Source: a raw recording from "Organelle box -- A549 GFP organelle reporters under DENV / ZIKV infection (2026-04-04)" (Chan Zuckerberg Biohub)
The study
Live A549 human lung adenocarcinoma cells, each well carrying one GFP-tagged organelle marker, were imaged in 3D every 6 h on a spinning-disk confocal under three conditions: uninfected, Dengue-virus-infected and Zika-virus-infected. The collection follows organelles and cell appearance over time, with and without infection.

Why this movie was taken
It is one of nine uninfected control fields for the EDC4 marker, all from well D1; fields may overlap and are not independent replicates. Left panel: GFP-tagged EDC4, a marker for P-bodies, as a maximum projection that may not span the cells' whole depth, reduced in size and shown with gamma 0.7 and fixed contrast; the brightest parts can saturate. Right panel: label-free phase of the same field, one plane, reconstructed from brightfield. 0.352 µm per pixel. Five frames, at 0, 6, 12, 18 and 24 h after the first frame. No virus was added to this well; in infected wells filming began a few hours after virus addition. Cells can move, divide or detach unseen between frames. No correction for bleaching, drift or focus. Nobody chose this field for what it shows.

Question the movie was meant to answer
Without virus, how do the EDC4 signal, cell shape and cell number behave over 24 h, as a baseline for the infected wells?

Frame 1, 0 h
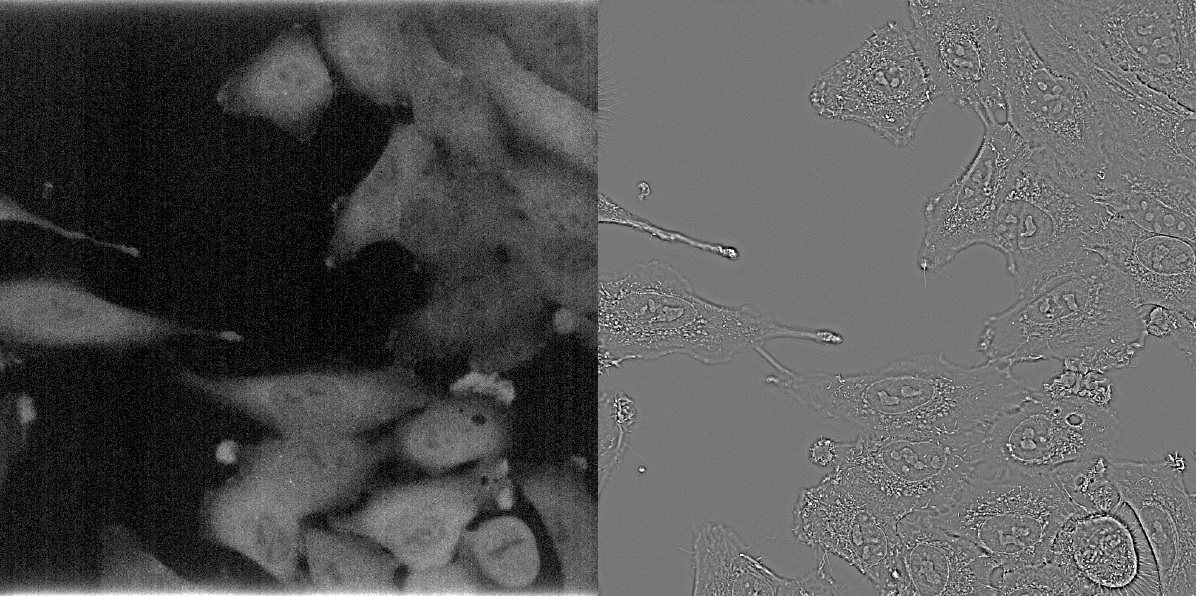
These are A549 cells, a migratory lung-cancer epithelial line, carrying GFP-tagged EDC4. EDC4 is known from other work as the scaffold that brings the decapping enzyme DCP2 together with its activator DCP1, so that mRNA 5′ caps are removed and the transcripts degraded. It concentrates in P-bodies, membraneless condensates that exchange with a cytoplasmic pool and depend on available untranslated mRNA. Flaviviruses can disturb P-bodies, so this virus-free well shows how much the marker, cell shape and cell number vary on their own.

At the start, most detectable EDC4 signal is diffuse through the cell bodies, with only a few faint specks that could be P-bodies. Small condensates may be lost in the noise and reduced resolution, and some of the dim haze could be autofluorescence. Nucleoli and vacuoles exclude the signal.

The cells form a loose, subconfluent sheet bordering open substrate. Spread cells have prominent nucleoli, as expected in interphase, while two cells at the gap extend thin processes with bulbous tips, probably retracting tails of migrating cells. The culture is proliferating: one rounded cell has a dark central bar where chromosomes likely exclude EDC4, consistent with metaphase. Bright, blebbed clumps between cells are probably remnants of dying cells, so some loss occurs without virus.

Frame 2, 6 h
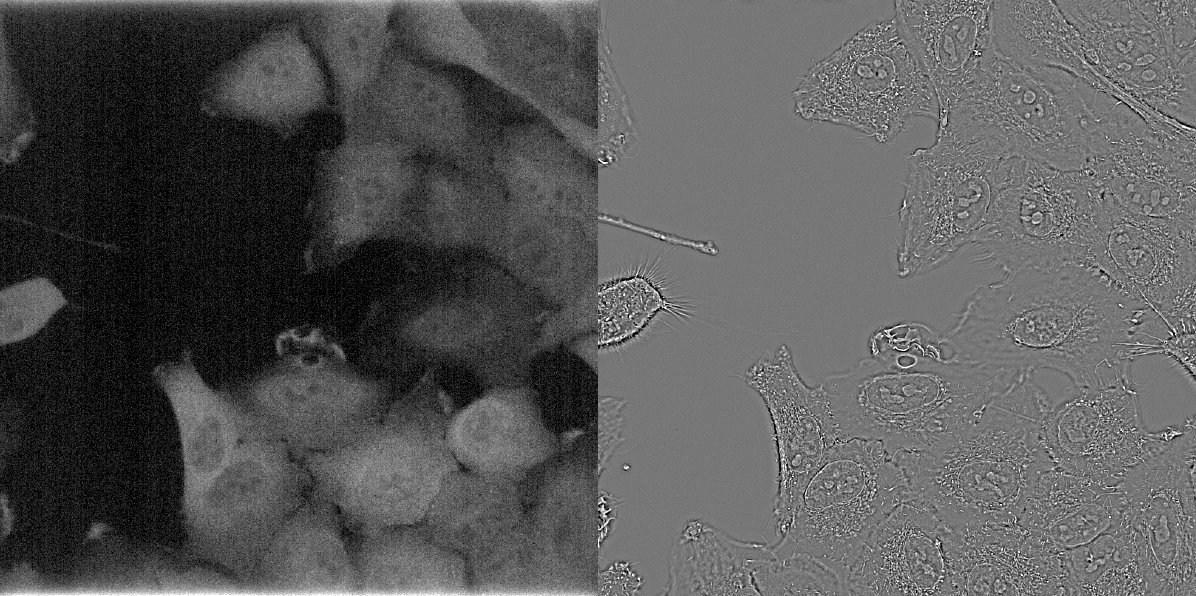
The cells have rearranged at the gap without any clear change in EDC4 organization. The marker stays mostly diffuse, and nuclei now stand out as dimmer ovals in two cells at the lower margin, as expected for a largely cytoplasmic protein. The few specks seen earlier have no clear counterparts, but they were too faint to show that P-bodies dissolved.

The isolated cell with a long tail has probably pulled it in and become compact, leaving a fringe of fine spikes; one long fibre still runs out roughly along the tail's former course, as a retraction fibre attached to the substrate would. This supports the retracting-tail reading, with actomyosin contraction the likely driver. A second compact cell with similar fibres has appeared at the opposite edge of the field; either cell could be contracting or rounding for division. The other process keeps its tip almost in place while its signal fades, so it may be anchored and losing cytoplasm. Cells in the sheet have spread, and one at the margin has elongated.

The presumed metaphase cell is no longer rounded. Two flat interphase cells with neighbouring nuclei lie in its place and are probably its daughters, although division itself went unseen. A vacuolated remnant now abuts a living cell, but its origin is unclear.

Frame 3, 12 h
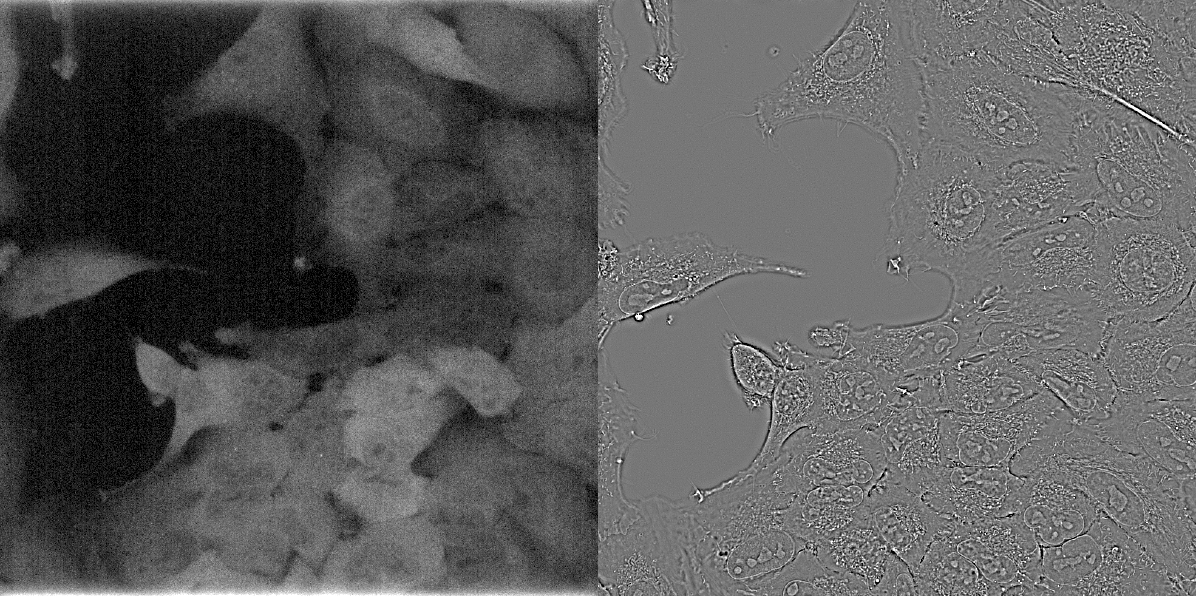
The sheet is filling mainly with more cells: visible nuclei rise by about half, from roughly 23 to 34, while the area covered grows from about two thirds to three quarters of the field. Division probably supplies many of them, though immigration could contribute. At the lower margin, two small neighbouring cells, equally strong in EDC4, stand where one elongated bright cell stood at 6 h; one is compact and ovoid, the other tapers to an anchored tail. They are probably its daughters, with division unseen. A patch of adjoining strong EDC4 expressors has likewise replaced two bright cells, as expected if daughters inherit similar expression, but rearrangement could also explain it.

EDC4 remains mostly diffuse and excluded from nucleoli. One or two pinpoints could be P-bodies, but they are too faint and isolated to show assembly. Brightness differs more between neighbours than over time, probably reflecting expression and cell thickness.

The free margin now forms smooth concave arcs between anchored points, consistent with contractile actin cables pulling on adhesions. A long, spread cell occupies the left edge near the former compact cell; if it is the same cell, its contraction was reversible. A new process with a crumpled tip has entered the open area from above. The vacuolated remnant has left its earlier position; whether it detached, moved or was engulfed went unseen.

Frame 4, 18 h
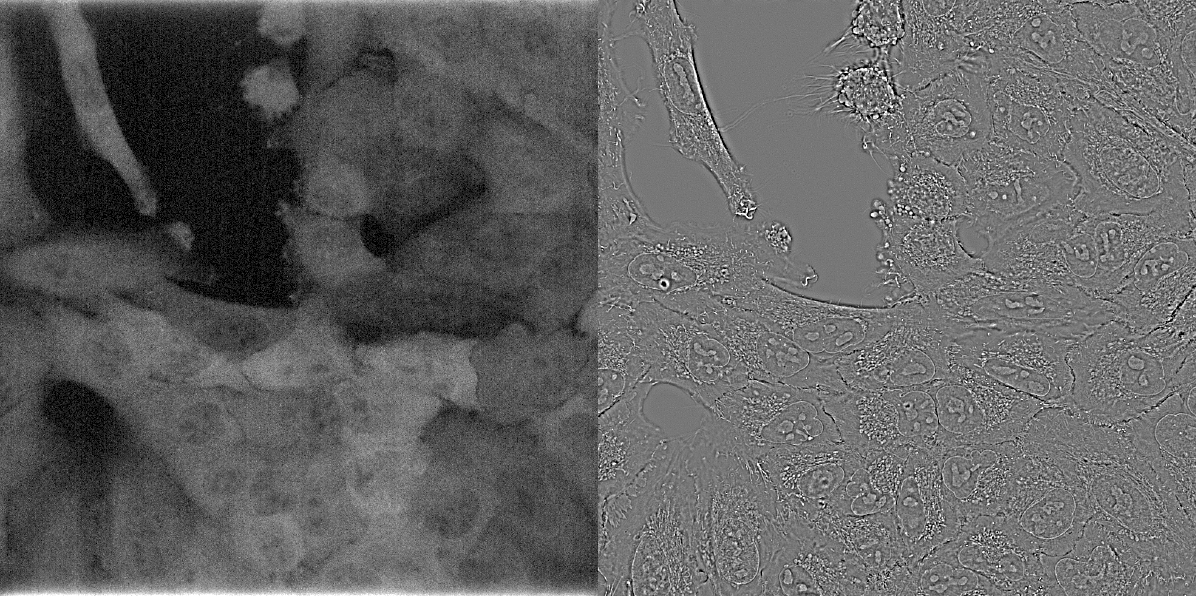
The lower and left-hand cells have now joined across the open substrate, leaving a small hole, so migration and spreading are carrying the culture toward confluence. Visible nuclei rise from about 34 to 40; division probably contributes, but immigration could too.

At the upper margin, the broad, spread cell seen at 12 h is gone, and two compact, granular, blebbed cells joined by a short strand sit nearby. Fine fibres reach from one of them to the lost cell's former corner, consistent with retraction fibres left by rounding. A second pair of compact granular cells, with small blebs along the free edge, lies further down the same margin. Two side-by-side pairs suggest recent divisions, since bridged, blebbing cells are typical of late cytokinesis, but stress or early death would also cause blebbing; without visible chromosomes, neither is established.

A spindle cell now extends from above, nucleus included, and its crumpled tip closely resembles the one at the end of the process seen there at 12 h. If it is the same process, its tip advanced about 57 µm in 6 h, roughly 9 µm per hour, so here the process led the cell rather than trailing it.

EDC4 stays diffuse, only slightly dimmer in some nuclei, and without convincing P-bodies, so crowding and shape change have not visibly driven condensation.

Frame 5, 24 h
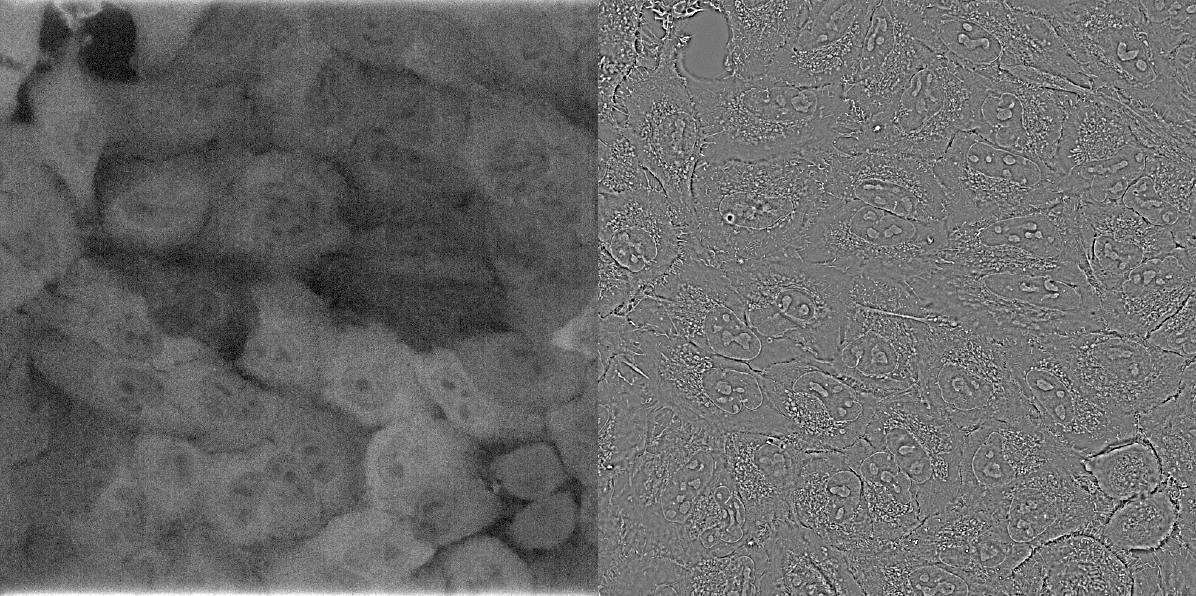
The sheet has nearly closed: in 6 h, flat cells have filled most of the large gap and the small lower hole, leaving an opening near the upper left edge. Migration and spreading probably did most of this, since visible nuclei barely increase (about 40 to 42) while covered area grows from about 90% to nearly all of the field. A cell with a ring-like vacuole, probably one that bordered the gap at 18 h, now lies within its former area. Its EDC4 signal is stronger around the nucleus and weaker toward the edge, as expected where a spread cell thins.

Both compact, granular pairs are gone from the former gap margin, and near each site two flat cells with neighbouring nuclei and clear nucleoli now lie. They are probably the same cells re-spread, which argues against death and favours recent division, although their paths went unseen. A tapered cell near the remaining opening could be the former spindle cell, now integrated into the sheet.

At lower right, two adjoining compact cells with smooth outlines and no clear nucleoli, still touching over a short contact, are probably new daughters, though division went unseen. EDC4 remains diffuse and dim in nucleoli, without convincing P-bodies. As a baseline, crowding and shape change markedly without virus, but visible EDC4 organization does not.

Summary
EDC4 is known from other work as a decapping scaffold shared between P-bodies and a cytoplasmic pool. Here the marker stayed mostly in the diffuse pool while a loose culture became a nearly continuous sheet.

At 0 h, cells bordered wide open substrate, and one rounded cell had a central bar consistent with metaphase. By 6 h two flat cells occupied its place, and an isolated cell had become compact, leaving probable retraction fibres. By 12 h visible nuclei had risen by about half, a pair of small bright cells had replaced one elongated cell, and the free margin formed concave arcs, probably under actomyosin tension. At 18 h the lower and left-hand cells had joined, a spindle cell had advanced from above, and two pairs of compact, blebbed cells stood along the gap. By 24 h flat cell pairs lay near both sites, only a small opening remained near the upper left, and two adjoining smooth cells at lower right were probably daughters. Division, migration and spreading probably filled the gap together, while bright remnants suggest some death. Exclusion from nucleoli persisted.

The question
This movie answers it partly. EDC4 stays mostly diffuse in all five frames, with faint specks at 0 and 12 h but no convincing P-bodies. Mean signal within the cell-covered area rises by about a third, but the brightest tenth of that area hardly changes; thin, dim margins disappear, so this does not show higher expression per cell. Cells shift from spread or elongated forms at an open edge (0–12 h) to a flattened sheet (18–24 h), with compact cells at every time point. Covered area rises from about 58% to nearly all of the field while visible nuclei rise from about 21 to 42, so area per nucleus changes little (roughly 1,200 to 1,050 µm²): the gap is filled mostly by more cells, not larger ones. A doubling in 24 h fits division, but immigration cannot be excluded. Noise, reduced resolution, projection limits, uncorrected bleaching and 6 h intervals leave small P-bodies, per-cell expression, division and death unresolved, and this is one field from one well.

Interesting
1. P-bodies are strikingly scarce for an EDC4 reporter. This is not only a detection limit: under the same display, bright EDC4 puncta are plain in a cell of another uninfected field of this well, and in some cells of a dengue-well and a Zika-well field from the first frame. Conspicuous puncta thus seem confined to a minority of cells, often with a dim diffuse background, so their presence alone cannot be read as infection. The tagged protein may be mostly unassembled in the rest, or part of the haze may not be EDC4. I am confident in the contrast, not the cause. Co-stain EDC4, DCP1A and DDX6, and test arsenite to promote P-bodies and cycloheximide to dissolve them.

2. Strong EDC4 expressors lie side by side from 12 to 24 h, beside dim neighbours. Clonal inheritance of expression is plausible, with moderate to low confidence, since thickness and rearrangement also matter. Lineage tracking every 10 minutes with a volume marker would test it.

3. Compact cells recur, often in pairs, and flat pairs with neighbouring nuclei lie near the 18 h sites 6 h later. This favours mitotic rounding and re-spreading, with retraction fibres preserving adhesion sites, as known from other dividing cells [PMC7614879], although the single compact cells at 6 h could be contracting. P-bodies labelled by DCP1A disassemble before mitosis and return in late cytokinesis [PMC3534667], so recent division could lower their number here, but it cannot explain their absence from interphase cells. I am confident in the compaction and moderately in division. Rapid imaging with chromatin and actin markers, plus ROCK inhibition, would distinguish these.

